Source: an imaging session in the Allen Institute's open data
# A mouse stops working, and its visual cortex seems to redraw only the vertical stripes

For eighteen minutes this mouse missed nothing. It ran on a disc, watched a motionless pattern of stripes, and licked for water each of the 102 times the stripes turned. Then it stopped, and ignored 248 of the remaining 249 changes while it ran on.

Its primary visual cortex (V1) went on announcing the changes. But a few minutes after the mouse quit, the set of neurons that stood for a given vertical pattern was largely exchanged for another. The neurons that stood for horizontal patterns kept their jobs. This looks like rapid rewiring, except that the old set came back for a few seconds when the mouse paused in its running. The likeliest explanation is that the eyes had moved sideways, and that these neurons report, for as long as the animal looks, exactly where the stripes lie on the retina. No eye measurements were available, so that explanation is an inference from the neurons.

## The circuit and the experiment

V1 receives the retinal image by way of the thalamus, mainly in layer 4, and elaborates it in layers 2 and 3. Its neurons are known to prefer edges of particular orientations. "Simple" cells also need the light and dark parts of the pattern to fall in the right places, whereas "complex" cells accept the right orientation in any position.

The animal was a five-month-old female whose neurons, excitatory and inhibitory alike, carried the calcium indicator jGCaMP8s, concentrated in their cell bodies. Two-photon imaging followed 4,035 neurons about 9.5 times a second. They lay in eight planes, each 400 µm square, from 47 to 320 µm deep, roughly from the bottom of layer 1 to the top of layer 4. Activity is given as ΔF/F, the percentage rise in a cell's fluorescence over its baseline.

The session belongs to an early stage of training in change detection. A stationary grating stayed on the screen, typically for 8.5 seconds and at most for 39, and then switched between vertical and horizontal (assuming the usual convention for its angle) with no blank between. Each orientation came in two versions, here called A and B, one being the other rotated by half a turn. I take this to swap the light and dark bars, as the neurons' responses suggest. The task lasted an hour and opened with five freely rewarded changes. Grey screens came before and after it, and a short film was shown ten times at the end. The mouse ran for 97% of the hour, at a median of 65 cm/s, so this is a portrait of the cortex of a sprinting animal.

## A motionless image keeps the cortex active

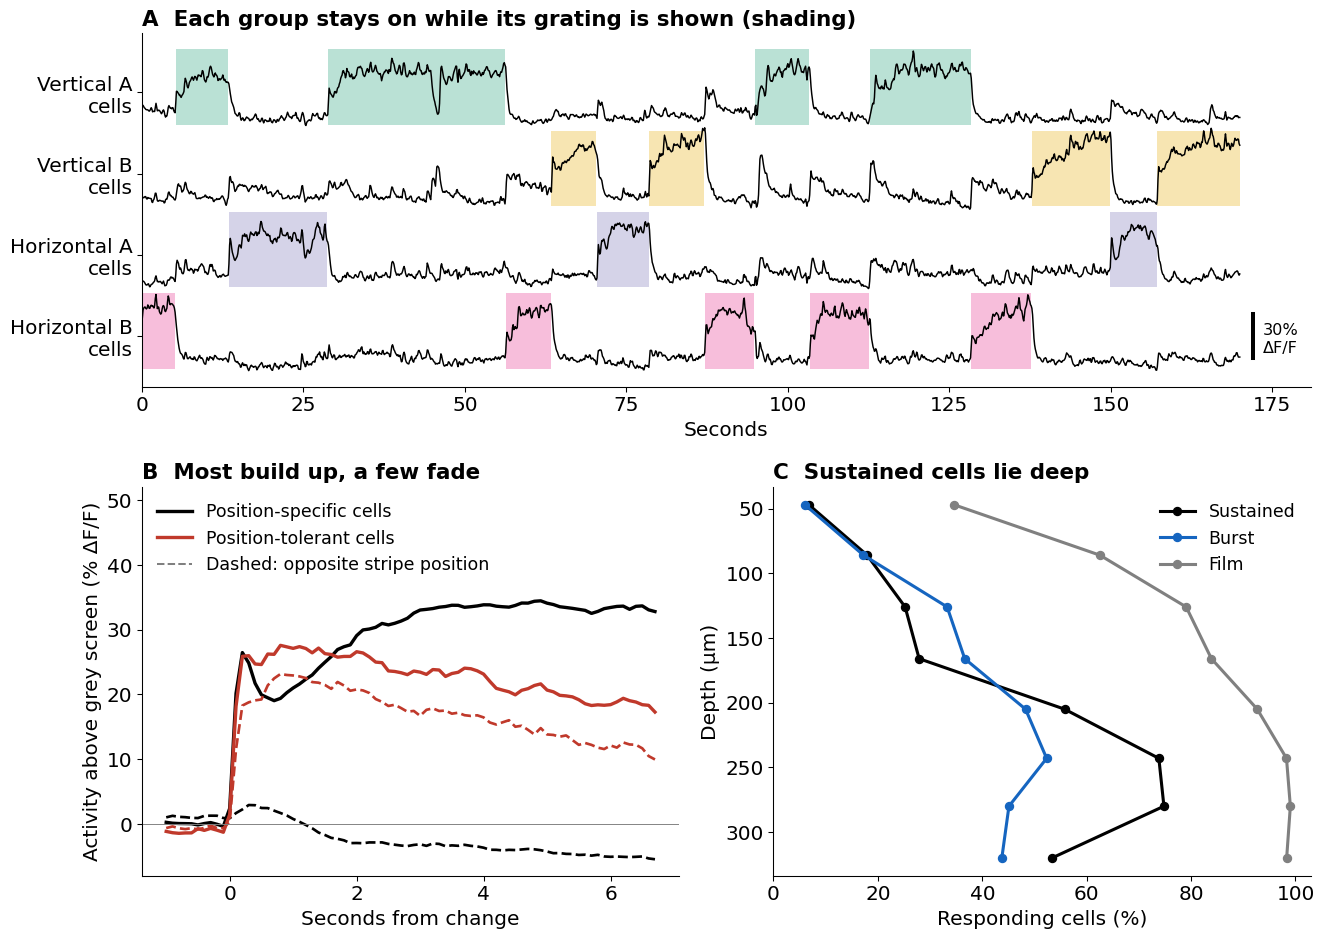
**1. Nearly half the neurons hold a lasting record of where the stripes are.** Each change set off a brief burst that peaked within 0.2 seconds. In minutes 25 to 60, each grating reliably drew about 15% of the neurons into this burst, and 38% joined it for at least one of the four. More neurons, 46%, were sustained: three to six seconds later they were still selective among the gratings and at least 10% ΔF/F above their level on a grey screen. None met that standard when the gratings' identities were shuffled. About a quarter of all neurons did both.

The sustained cells formed four groups of about 370 to 530, one per grating, which took turns being active (panel A). Their firing, estimated from the fluorescence, settled at about half its opening rate, but after that they did not tire. In 25 unusually long presentations, the active group stood at 30% ΔF/F after five seconds and 32% after fifteen. When its grating left the screen, its signal halved within 0.3 seconds. The activity therefore depends on the image being present and is not a memory of it.

Orientation alone was not enough for these cells. On trials not used to select them, 92% gave less than half their response to the other version of the same orientation, and on average that version did not excite them at all. They behave like simple cells. The probable mechanism is the classical one, in which inputs signalling light and dark occupy neighbouring strips of the receptive field, so that swapping the bars removes the excitation.

Why they stay on is less clear. Other work, using brief moving stimuli, shows that locomotion shifts V1 neurons from transient to sustained firing (Horrocks and colleagues, 2024), and small eye movements may keep refreshing the image. Here the horizontal groups kept about three quarters of their activity at a standstill. Most stops lasted only a second or two, however, too briefly to show what a resting mouse would do.

**2. Position-specific cells hold or gain while position-tolerant cells fade.** Among cells driven across the whole presentation, 1,302 were strictly position-specific, giving less than a quarter of their response to the opposite version. After the burst they dipped and then climbed, from 21.4% ΔF/F at one second to 33.5% at five to six seconds (panel B). About two thirds of them rose. The 147 tolerant, complex-like cells, which gave more than half their response to the opposite version, declined on average from 26.7% to 19.5%, although only just over half fell. Both trends held for both orientations, on trials with uninterrupted running and no licking. As the mouse keeps looking, the population's message shifts towards the exact placement of the bars.

The climb probably overstates the change in firing, because calcium accumulates and the indicator is not linear. Estimated firing rose by only 8% in the specific cells, while it fell by 30% in the tolerant ones. The difference between the two classes is the firmer result. Rising and falling forms of adaptation are known to coexist in mouse V1, governed by different inhibitory interneurons (Heintz and colleagues, 2022). My guess is that the tolerant cells here include interneurons that pool many neighbours, and that their fading releases the specific cells. Cell types could not be identified in this recording.

**3. The lasting record is concentrated deep in the imaged column.** Sustained cells made up 7% of neurons at 47 µm, 24% at 86–166 µm, 74% at 243–280 µm and 53% at 320 µm (panel C). The shallow record was faint but legible, since any one plane identified the grating on at least 96% of presentations. Between 86 and 166 µm, 63–84% of cells responded repeatably to the film. Across all depths, so did three quarters of the neurons with neither a burst nor a sustained response to gratings.

The gradient survived comparing cells with equal measurement noise. Its steepest step, though, falls between the two sets of planes imaged by separate laser beams, so the sharpness of that step is uncertain. In anaesthetised mice, responsiveness to gratings is known to rise from layer 2 towards layer 4 (O'Herron and colleagues, 2020). Probably the deeper cells inherit a steady signal from the thalamus and layer 4, while most upper cells need movement or richer patterns to respond strongly.

Sideways there was almost no order. Cells lying within 50 µm of the same vertical line, in different planes, shared an orientation no more often than chance. They preferred the same version of the horizontal grating 52% of the time, against 51% for shuffled positions. The four groups are thoroughly intermingled.

## The mouse quits, and the signal continues

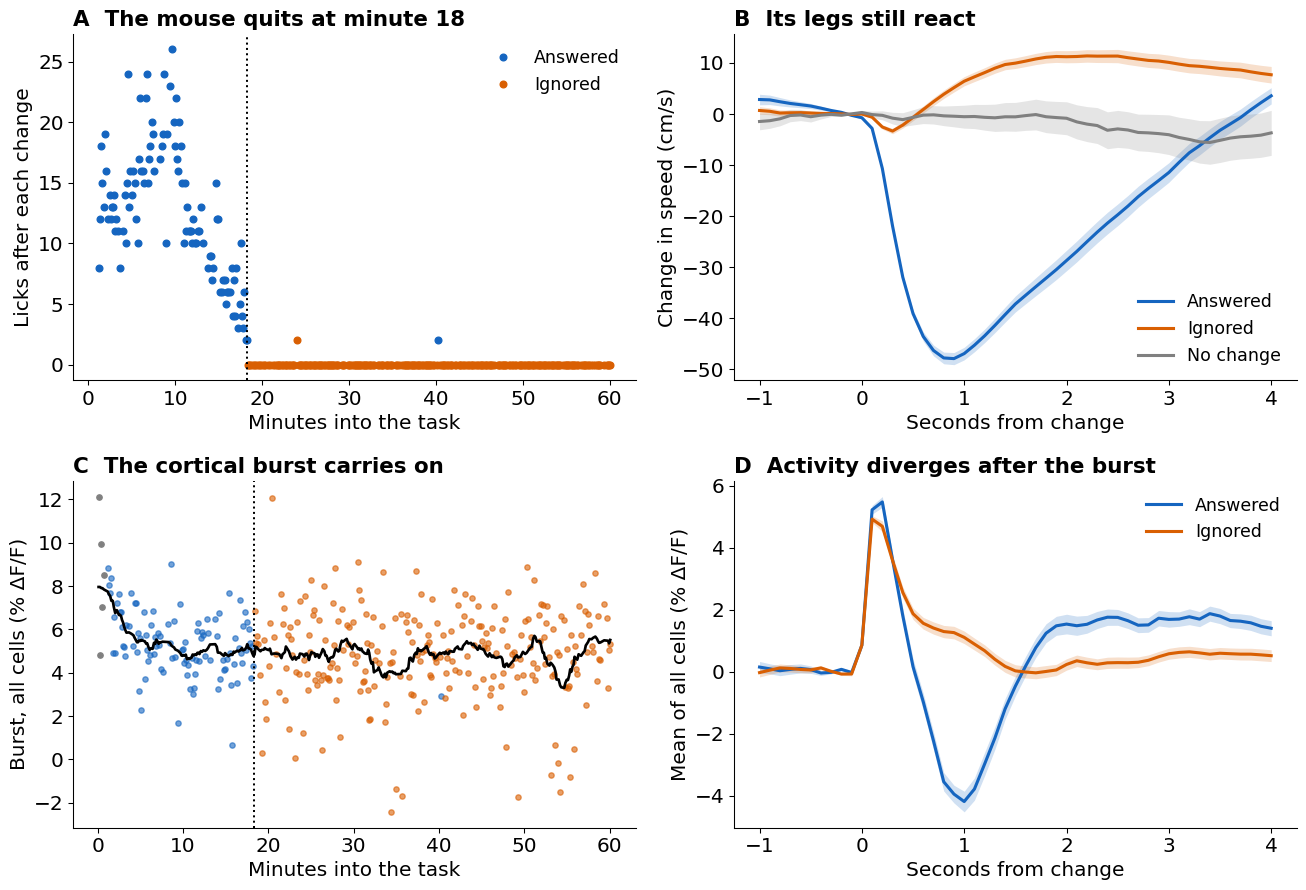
**4. V1 reports the changes that the mouse ignores.** The mouse's unbroken run was not indiscriminate licking. It cut 19 trials short by licking too early, but it answered changes with a median delay of 0.50 seconds and did not respond on any of the 15 sham trials in that period, when the grating stayed the same. Its appetite seemed to run down, however. Licks per reward fell from about 15 early on to 4 over the last ten rewards, and reaction time lengthened from 0.47 to 0.55 seconds. After 0.74 ml of water, a gradual loss of vigour ended in an abrupt loss of responding (panel A).

The cortical burst had no such step (panel C). Averaged over all neurons, it was 5.1% ΔF/F for the last twenty answered changes and 5.1% for the first twenty ignored ones. Its main decline came much earlier, from 8.0% over the first ten changes to about 5% after five minutes, while every change was answered. Over the whole hour ignored changes evoked about 10% less than answered ones, largely because of that early decline, although the well-populated planes ranged from about a third weaker to 11% stronger. A readout of the population fitted only to answered changes detected 235 of the 248 ignored ones, and mistook 1 of 42 sham trials for a change.

The animal's legs show that the changes still reached its motor system, though not necessarily through V1 (panel B). While working, it braked from 59 to 11 cm/s at each change. After quitting, it still faltered by 3 cm/s a quarter of a second after a change, and then sped up by 11 cm/s. Sham trials produced neither effect. Satiety is the probable cause of its quitting, acting on circuits beyond V1 that turn a detected event into a lick.

## An apparent remapping

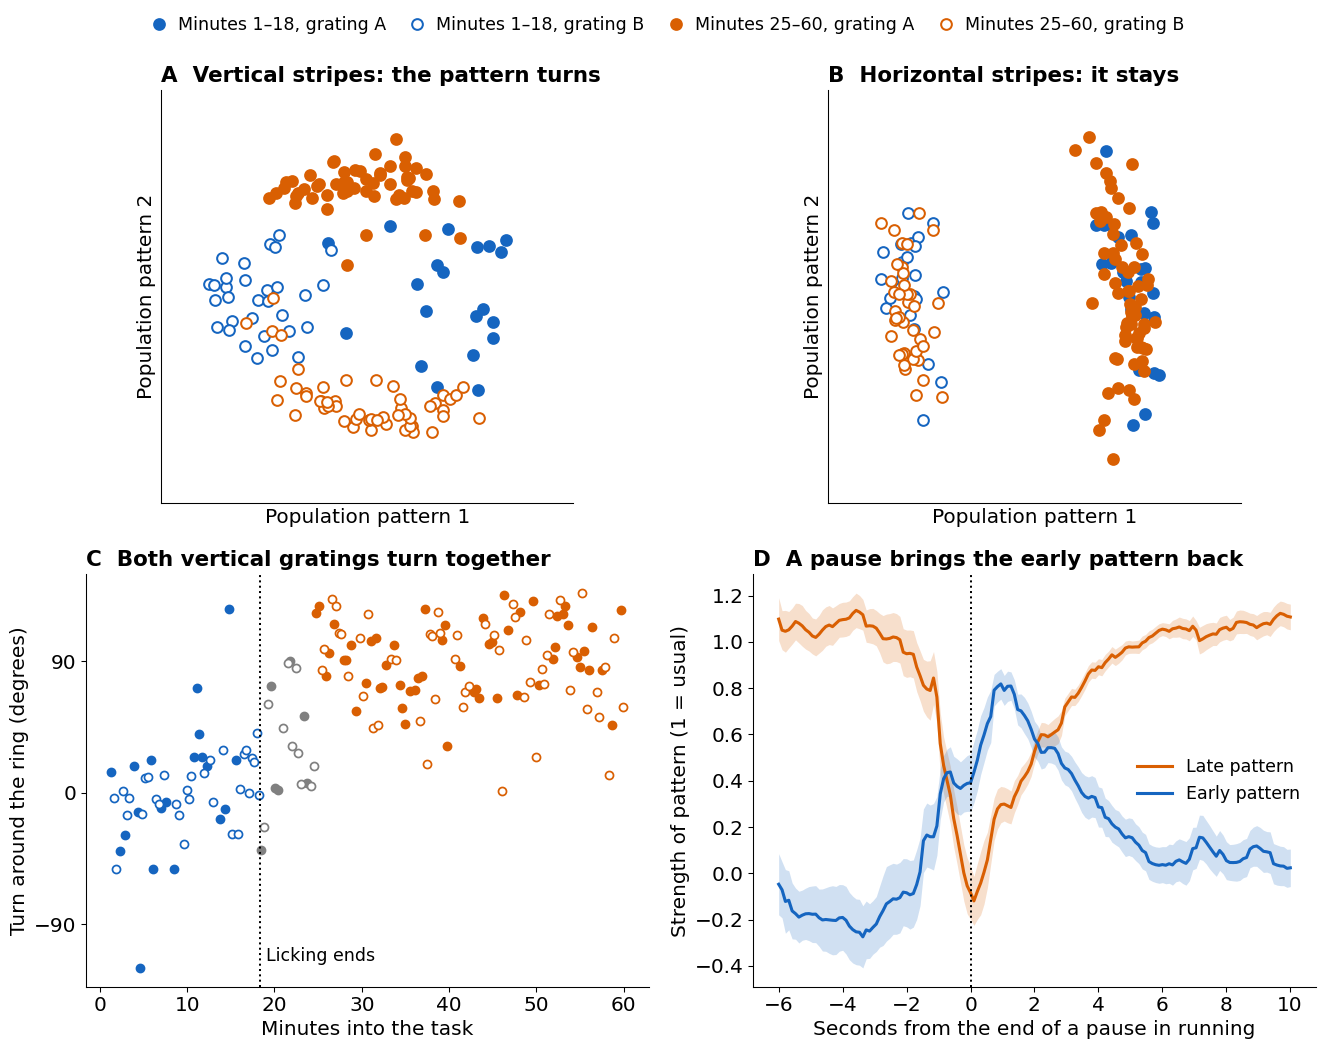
**5. The code for vertical stripes turns by a quarter of a cycle, and the code for horizontal stripes stays put.** Compare the working period with minutes 25 to 60. Of 1,223 neurons that clearly distinguished the two horizontal gratings in both periods, 2 reversed their preference. Of 707 that distinguished the two vertical gratings in both periods, 329 reversed, or 47%.

The population pattern separating A from B correlated at 0.82 between periods for horizontal stripes and at −0.01 for vertical stripes. Yet within each period the vertical pattern was highly repeatable, at 0.89 and 0.95. A readout fitted to the early period later told the horizontal gratings apart on every trial, and the vertical gratings on exactly half, which is chance. It never confused vertical with horizontal, so the information the task required was untouched.

The change had a simple geometry. When each presentation is plotted by the two strongest patterns of population activity, the vertical presentations lie on a ring, with A and B on opposite sides (panel A). A ring is what position-specific cells should produce as a repeating pattern slides across them, since one full circuit equals one light bar plus one dark bar. Between periods, A moved 91 degrees around the ring and B moved 86, and each of the seven well-populated planes gave a similar turn. That corresponds to the stripes sliding by half the width of a bar. The horizontal presentations stayed in their two separate clusters (panel B).

Any two unrelated codes would also lie at right angles, but this one really slid. Within the late period alone, the population's largest fluctuation between repeats of a vertical grating resembled the early pattern, with a correlation of 0.7. The upper and lower halves of the column agreed on each presentation's position around the ring to within a median of 5 degrees. Drift of the microscope's focus cannot account for this: it was 1.5 µm or less, and it would not have spared the horizontal cells mixed in among the vertical ones. Running speed at the time of measurement was also similar, at 63 and 67 cm/s.

The turn lagged behind quitting (panel C). The pattern crept by about 20 degrees while the mouse worked, swung back and forth for six minutes after regular licking ended, and settled near minute 25. That was within a minute of a stray bout of unrewarded licks, and just as the mouse went from a slower spell at 40 cm/s back to 65 cm/s. After that it showed no further trend.

**6. A pause in running brings the old code back within seconds.** Between minutes 25 and 60 the mouse made about 60 spontaneous pauses, typically 1.4 seconds long, without licking or reward. About half fell during vertical stripes. Around these pauses, the position on the ring swung from 93 degrees back to 8, close to its value in the working period. Randomly timed stand-ins for the pauses never gave less than 61 degrees in a thousand tries.

This was a return of the earlier pattern, more than a mere loss of activity (panel D). In the 1.5 seconds after running resumed, the early pattern rose from about zero to 62% of its original strength, while the late pattern fell to 22%. Over the next five or six seconds the late pattern took over again. The pattern for horizontal stripes lost less than a tenth of its strength in the same window.

Individual pauses varied. Of twelve that could be followed from before to after, ten moved towards the early position, by a median of 45 degrees over all twelve. Frequent stopping to drink does not explain the whole difference between periods. Six to nine seconds after the mouse last slowed, early and late positions still differed by about 70 degrees.

Synaptic rewiring is a poor explanation for a change that reverses in seconds, spares one orientation, and moves all depths together from trial to trial. A sideways shift of gaze predicts all three, because it slides vertical stripes across the retina and leaves horizontal stripes looking the same. Head-fixed mice are known to move their eyes mainly horizontally, in step with attempted head turns (Meyer and colleagues, 2020). My guess is that this mouse held its eyes in one position while attending to the spout or pausing, and in another during long stretches of fast running.

Other work has shown that changes in running and arousal can pass for "representational drift", the gradual change in which neurons encode a stimulus (Sadeh and Clopath, 2022). This session suggests that gaze can produce an extreme version, with no need for any neuron to change its tuning.

## What happens around a reward

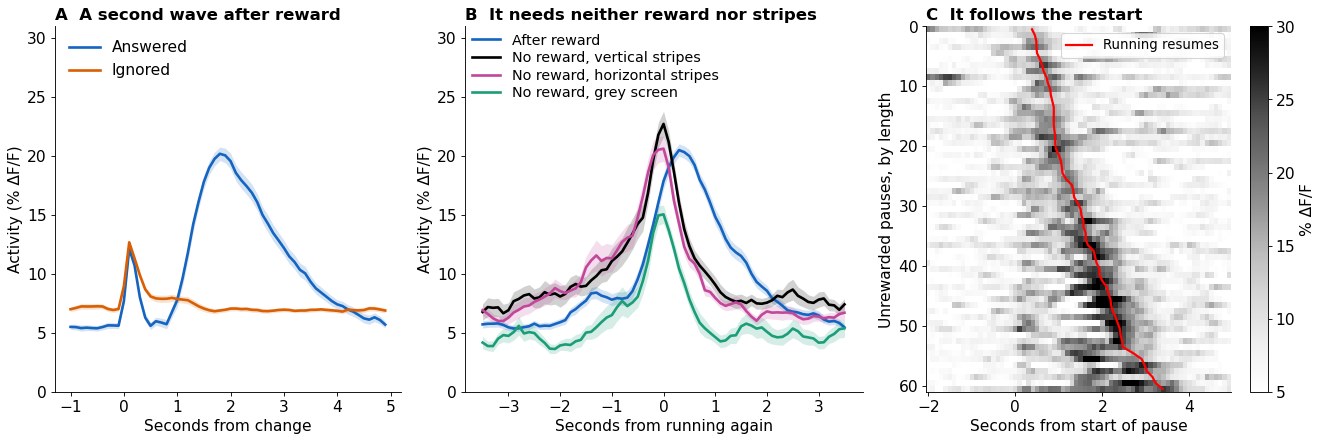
**7. An apparent reward response belongs to the restart of running.** About 11% of neurons, some 430, produced a second wave of activity peaking about 1.8 seconds after an answered change. The wave was absent after ignored changes (panel A), so it could easily be read as a response to water.

But that is also when the mouse set off again, a median of 1.5 seconds after the change. The same group was active at 59 of 61 unrewarded restarts, rising by 10% ΔF/F, compared with 11% after rewards. The remaining neurons rose by about 1%. The wave peaked as running resumed, or 0.3 seconds later on rewarded trials, and it came later when the pause was longer (panels B and C). It was much larger in the cell bodies than in the surrounding tissue.

The wave depended little on what the mouse saw. It reached 10% ΔF/F with either vertical or horizontal stripes, so it is unlikely to come from a sideways eye movement sweeping edges across receptive fields. It also reached 7% on a blank grey screen, appearing at all 17 restarts there. It is probably a movement or arousal signal, although some contribution from brain movement cannot be excluded.

One feature of rewarded trials is not explained by pausing. While the mouse drank, about a second after the change, the population fell well below its usual level (second figure, panel D), most strongly at 243 µm and deeper. The horizontal sustained cells dropped to 5% ΔF/F, against 15% at the same moment of ignored trials, before reaching the same plateau of about 30%. Unrewarded pauses lowered their plateau by a quarter at most, and seven ignored changes that caught the mouse moving slowly produced no extra dip. Hard braking, licking or reward may add a suppression of its own. These always occurred together, and the surrounding tissue also dimmed slightly, so the cause remains open.

## What this session adds

In this one running mouse, the deeper part of upper V1 carried a strong, lasting and very literal description of a still image. That description outlasted the animal's interest in the task. Two effects that looked cognitive had ties to movement: a remapping after disengagement was briefly undone by pauses in running, and an apparent reward response appeared whenever the mouse set off again.

The session cannot say whether training created any of this, and because the mouse quit only once, motivation is entangled with elapsed time. The gaze explanation does make a firm prediction. A recording of the eye should show a sideways shift of about half a bar's width, complete by minute 25, and a brief return at most pauses in running.

